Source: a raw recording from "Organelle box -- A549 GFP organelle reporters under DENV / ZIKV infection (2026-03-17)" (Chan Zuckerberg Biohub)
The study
Live A549 human lung adenocarcinoma cells, each well carrying one GFP-tagged organelle marker, were imaged in 3D every 6 h on a spinning-disk confocal in two uninfected wells, one Dengue-infected and one Zika-infected well.

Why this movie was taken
It is one uninfected control field among 35 fields with this marker (18 uninfected, 9 Dengue, 8 Zika), collected for comparison with the infected wells. Nobody chose it for what it shows. Left: GFP-tagged NPM1, a nucleolus marker, as a maximum projection that may not span the cells' whole depth; gamma 0.7, fixed contrast, brightest parts can saturate. Right: label-free phase, one plane, reconstructed from brightfield. No channel reports infection, and the machine-predicted channels are not shown. Five frames, at 0, 6, 12, 18 and 24 h after the first; 0.353 µm per pixel. No virus was added to this well; filming began a few hours after virus was added to the infected wells. Cells can move, divide or detach unseen between frames. Bleaching, drift and focus are uncorrected. Fields of one well may overlap and are not independent replicates.

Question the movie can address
Without virus, what do the NPM1 signal and the cells' number, shape and position do over 24 h?

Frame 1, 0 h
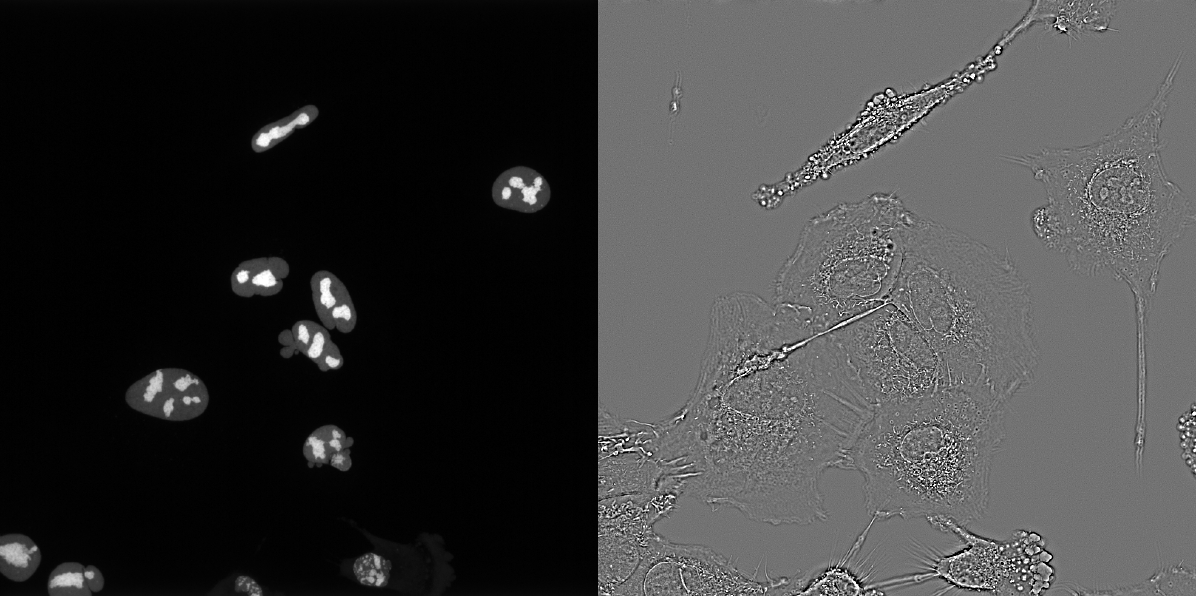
NPM1 is a multivalent, pentameric protein that builds the granular outer region of the nucleolus, where it condenses with ribosomal RNA and proteins while ribosomal subunits assemble. It exchanges with a dilute nucleoplasmic pool and, as known from other work, relocates when rRNA synthesis stops, DNA is damaged or the cell enters mitosis. Its distribution therefore reports nucleolar state. This uninfected field asks how far that distribution, and the cells themselves, change over a day without Dengue or Zika.

Most of the roughly eleven visible nuclei are in interphase, each with one to several dense, irregular NPM1 bodies in a dimmer nucleoplasm, consistent with active nucleoli. Several nuclei are lobed or carry buds containing NPM1 but mostly no nucleolus, so abnormal nuclear shape is already present without virus; weak lamina or faulty division could explain it, but neither is tested here.

The culture is sparse. A central group lies flat with broad lamellae, while neighbours are spindle-shaped or trail long, thin processes, probably retraction tails. At the lower edge, two neighbouring cells share the same unusual state: NPM1 broken into fine foci, and a matching faint signal in the cytoplasm. The one fully in view is blebby. They are probably sisters just out of mitosis, when NPM1 that had spread onto the chromosomes and into the cytoplasm is regathered into new nucleoli (chromosome coating: PMC4032110); stress or a leaky envelope in both is less likely.

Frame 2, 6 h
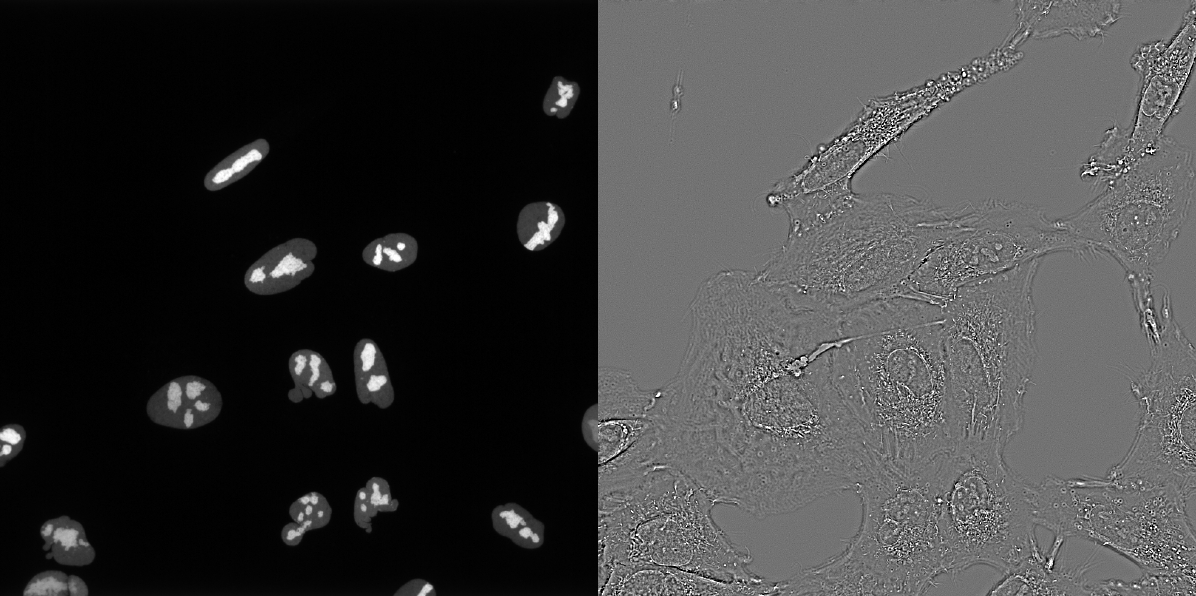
The uninfected culture has become more crowded, with about sixteen nuclei in view against eleven, through migration and possibly division. The central group reshuffled: the budded nucleus and its two-nucleolus neighbour separated, the latter shifting by more than a nuclear length. Each kept a recognisable nucleolar pattern, and the first kept its buds, so the envelope deformities last for hours in living cells. The spindle cell migrated to the group's edge with its rod-like nucleolus intact.

The two lower-edge cells with fine NPM1 foci are no longer recognisable, no corpse is evident, and no cell now shows an obvious cytoplasmic signal, as expected if new daughters finished nuclear import and rebuilt their nucleoli. Below the group, two small, misshapen nuclei with several small nucleoli lie side by side; they could be that pair, or include the budded nucleus seen there earlier. No mitosis was captured.

The large nucleus on the left kept four NPM1 bodies, now rounder, in a somewhat smaller nucleus. Nucleoli and nucleoplasm both dimmed by about 15%, so NPM1 has not simply moved from one to the other; a depth change or a lower NPM1 content fits as well as reduced rRNA synthesis. Typical neighbours stayed bright, so uniform bleaching is unlikely.

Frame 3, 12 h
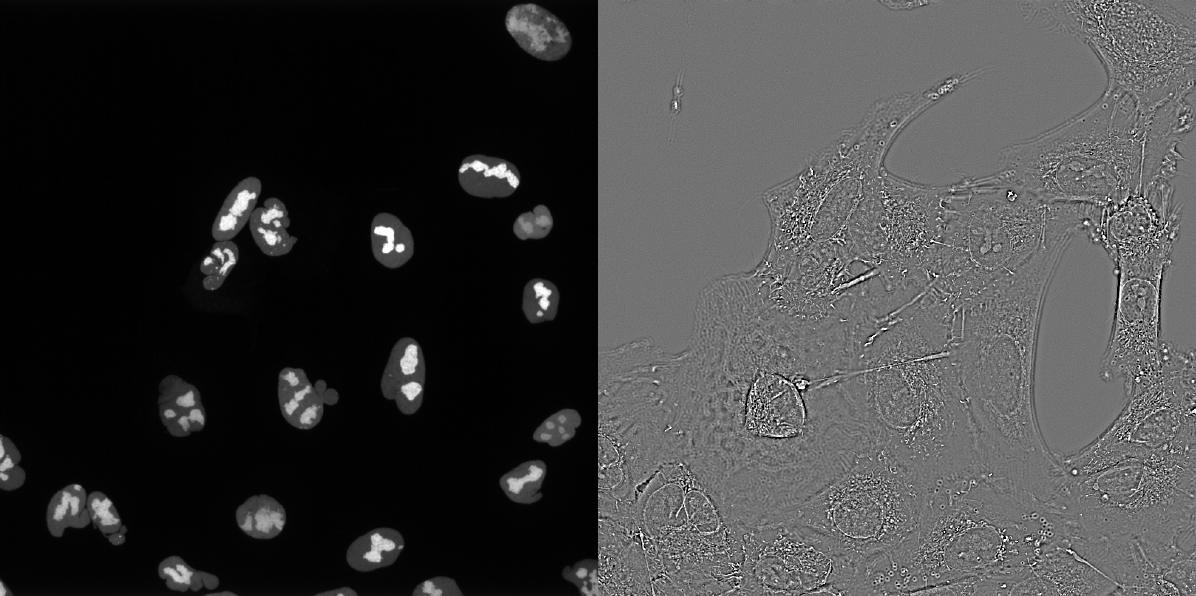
The uninfected population keeps growing denser, with about twenty-four nuclei in view against sixteen, through division between frames, immigration or both. Beside the former spindle cell, two close, misshapen nuclei lie where a large lobed nucleus was, and both cells have faint cytoplasmic NPM1, stronger in the lower one. They are probably its new daughters, still clearing NPM1 from the cytoplasm. A close pair at the lower left could be another, but no mitotic figure is visible. The spindle cell has joined the group and broadened, while its nucleus keeps elongated nucleoli.

One central nucleus now has an L-shaped NPM1 body and a round one instead of three separate bodies. Nucleoli are known to coalesce like viscous liquids, so two probably fused, although nuclear rotation could mimic this in projection. Its budded neighbour retains its buds, apparently swung to its other side.

The large, dim nucleus has probably crumpled: in the same broad, flat cell, one nucleus with similarly dim NPM1 bodies now covers about 185 µm² against 324. The sharp border in phase fits the nucleus, not the cell, whose lamella stays spread; a local pull or an overlying cell could fold it. Weak NPM1 contrast in a few other nuclei, including one very large nucleus with ragged, spread NPM1, shows that nucleolar variation arises without virus; reduced rRNA synthesis, cell-cycle stage or expression could explain it.

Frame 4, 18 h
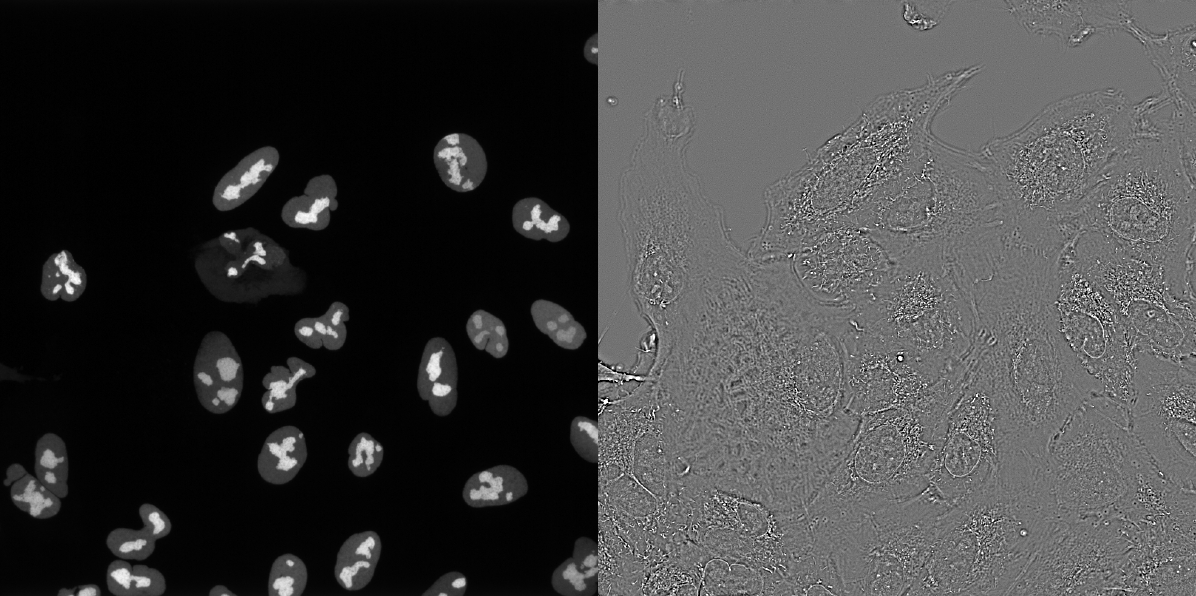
The uninfected cells are approaching confluence: about twenty-seven nuclei are in view against twenty-four, and the oval gap on the right has filled, while an elongated cell now extends into open space on the left. Division or immigration could account for the gain; no mitosis is visible.

Below the former spindle cell, one cell has NPM1 throughout its cytoplasm and dim nucleoplasm, yet bright nucleoli. Its probable predecessor had a faint halo at 12 h, about six times weaker. Leftover mitotic NPM1 should fall with time, and the likely sister beside it has no clear halo, so nuclear-envelope rupture is the better explanation: it would leak the dilute pool while condensates hold theirs. The cell still looks attached in phase. A process entering from the left edge also carries NPM1, but its nucleus is out of view.

The large nucleus with dim, rounded NPM1 bodies is smooth again in its broad, flat cell, so the crumpling was probably reversible. Two neighbours on the right have smooth NPM1 bodies only about twice as bright as an unusually bright nucleoplasm, so NPM1 partition itself varies without virus. Two misshapen nuclei near the budded nucleus's former site could be its daughters, or one reshaped and one newcomer. The two-nucleolus nucleus kept its notch and both bodies, showing that some nucleoli stay stable while neighbours reorganise.

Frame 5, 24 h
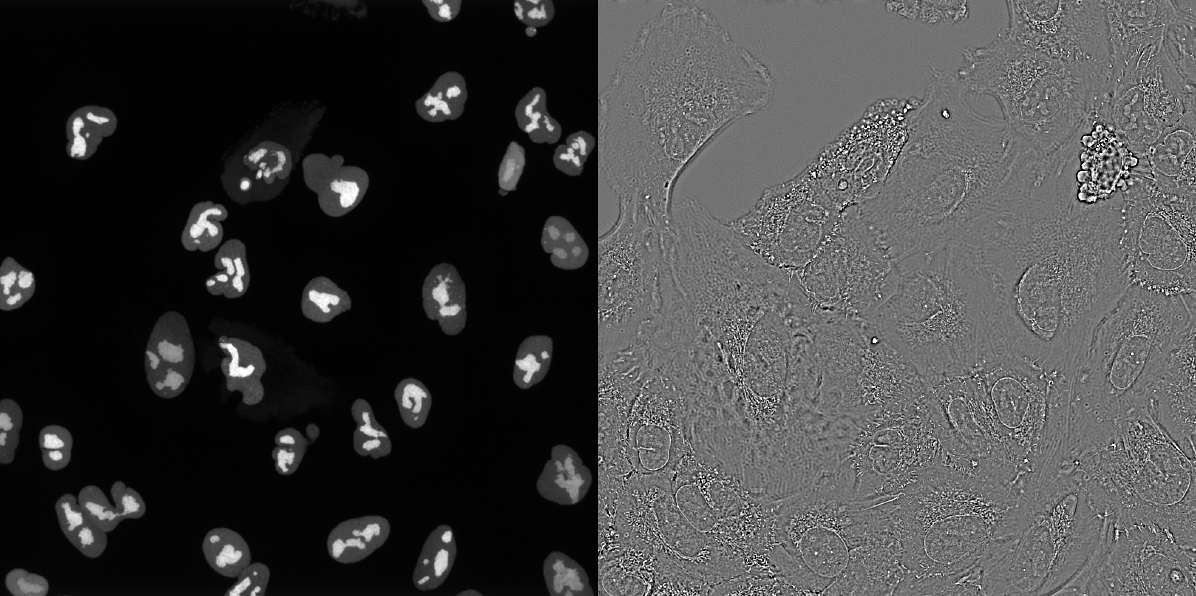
The uninfected layer keeps filling, with about thirty-three nuclei in view against twenty-seven, and a cell at the upper left has spread a broad lamella into the remaining gap. The count has tripled in a day. A549 cells have been measured to double in about 22 h (PMC1368995), so immigration probably added to unseen divisions; fixed debris kept its place to 18 h, so field drift explains little of the rise.

One cell on the right is rounded into a cluster of blebs, its nucleus is small, and NPM1 has largely lost its nucleolar enrichment. It may be dying by apoptosis, but its nucleus is not fragmented, and a blebbed cell in another uninfected field respread within 6 h. A non-blebbing neighbour has equally weak NPM1 contrast.

Three cells now have cytoplasmic NPM1. One, at the free edge, has a separate micronucleus-like body and fragmented nucleoli; another has a lobed nucleus with better-retained nucleoplasmic signal; the third is a blebby cell cut off by the upper border. The edge cell's detached body recalls the leaky 18 h cell, but a nucleus with clean cytoplasm lies at that cell's old site, so neither movement nor resealing can be shown.

Elsewhere, a lobed nucleus kept its lobes while its elongated nucleolus compacted. The notched nucleus kept both bodies, though one frayed, with small foci nearby. The large nucleus kept its dim bodies, now less regular, so that dimness lasts for hours.

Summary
NPM1 condenses with rRNA and ribosomal proteins in the nucleolus's outer region and exchanges with a dilute nucleoplasmic pool. Its pattern therefore reports nucleolar and nuclear-envelope state. Over 24 h without virus, most interphase cells kept bright, irregular nucleoli while the sparse culture became a nearly continuous layer. About 11, 16, 24, 27 and 33 nuclei were in view at successive times. Early on, cells were flat-spread or spindle-shaped, and later they packed together. Unseen division plus immigration probably explains the gain; fixed debris shows negligible field drift to 18 h.

Individual nuclei varied. Some kept recognisable nucleoli for hours, and one showed possible fusion by 12 h. Lobes and buds were present throughout. Cytoplasmic NPM1 appeared in two adjacent cells with fragmented nucleoli at 0 h, faintly in an adjacent pair at 12 h, strongly in one of these probable sisters and in a process at the field's edge at 18 h, and in three cells at 24 h. The paired cases probably mark recent mitotic exit. One large nucleus crumpled at 12 h inside a cell that stayed flat, and was probably smooth again by 18 h. One cell was strongly blebbed, and possibly dying, at 24 h.

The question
The movie answers partly. All five frames show NPM1 remaining mainly nucleolar in most nuclei, nuclei in view tripling, and cells moving, spreading and packing together. All but the 6 h frame show cytoplasmic NPM1, so that sign is not specific to infection; nor is strong blebbing. Dim or rounded nucleoli, weak nucleolar contrast and misshapen nuclei also arise without virus.

The movie cannot give a division rate, because no mitosis was captured and cells cross the field edge. Six-hour gaps leave many identities uncertain, and uncorrected focus, bleaching and saturation limit claims about NPM1 amount. One field cannot give population frequencies, and the blebbed cell's fate is unknown. Infected fields should be compared at matched time and cell density, counting paired, newly divided cells separately.

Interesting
1. Cytoplasmic NPM1 has two probable sources here. Adjacent pairs at 0 and 12 h fit recent mitosis. At 18 h one cell's halo was about six times stronger than its probable predecessor's, while its nucleoli stayed bright, which fits envelope rupture releasing the dilute pool while condensates hold theirs. I am moderately confident of leakage, less so of its cause. In fibroblasts, nuclear blebs typically form within 12 h of mitosis and rupture repeatedly (PMC13761373). Imaging an NLS reporter with BAF or lamin every few minutes would test rupture and repair.

2. A large nucleus in a very broad, flat cell has dim NPM1 bodies throughout 6 to 24 h, although its crumpling at 12 h makes continuity probable, not certain. It could be a polyploid, senescent-like cell with low rRNA synthesis; this is a guess. EU labelling, DNA content and p21 staining would test it.

3. The spindle cell's nucleolus stayed elongated along its narrow nucleus from 0 to 18 h, although the cell had broadened. Chromatin or nuclear shape may stop it rounding up. The shape match is clear; the mechanism is uncertain. Confining nuclei on micropatterns, with and without Pol I inhibition, would separate these influences.

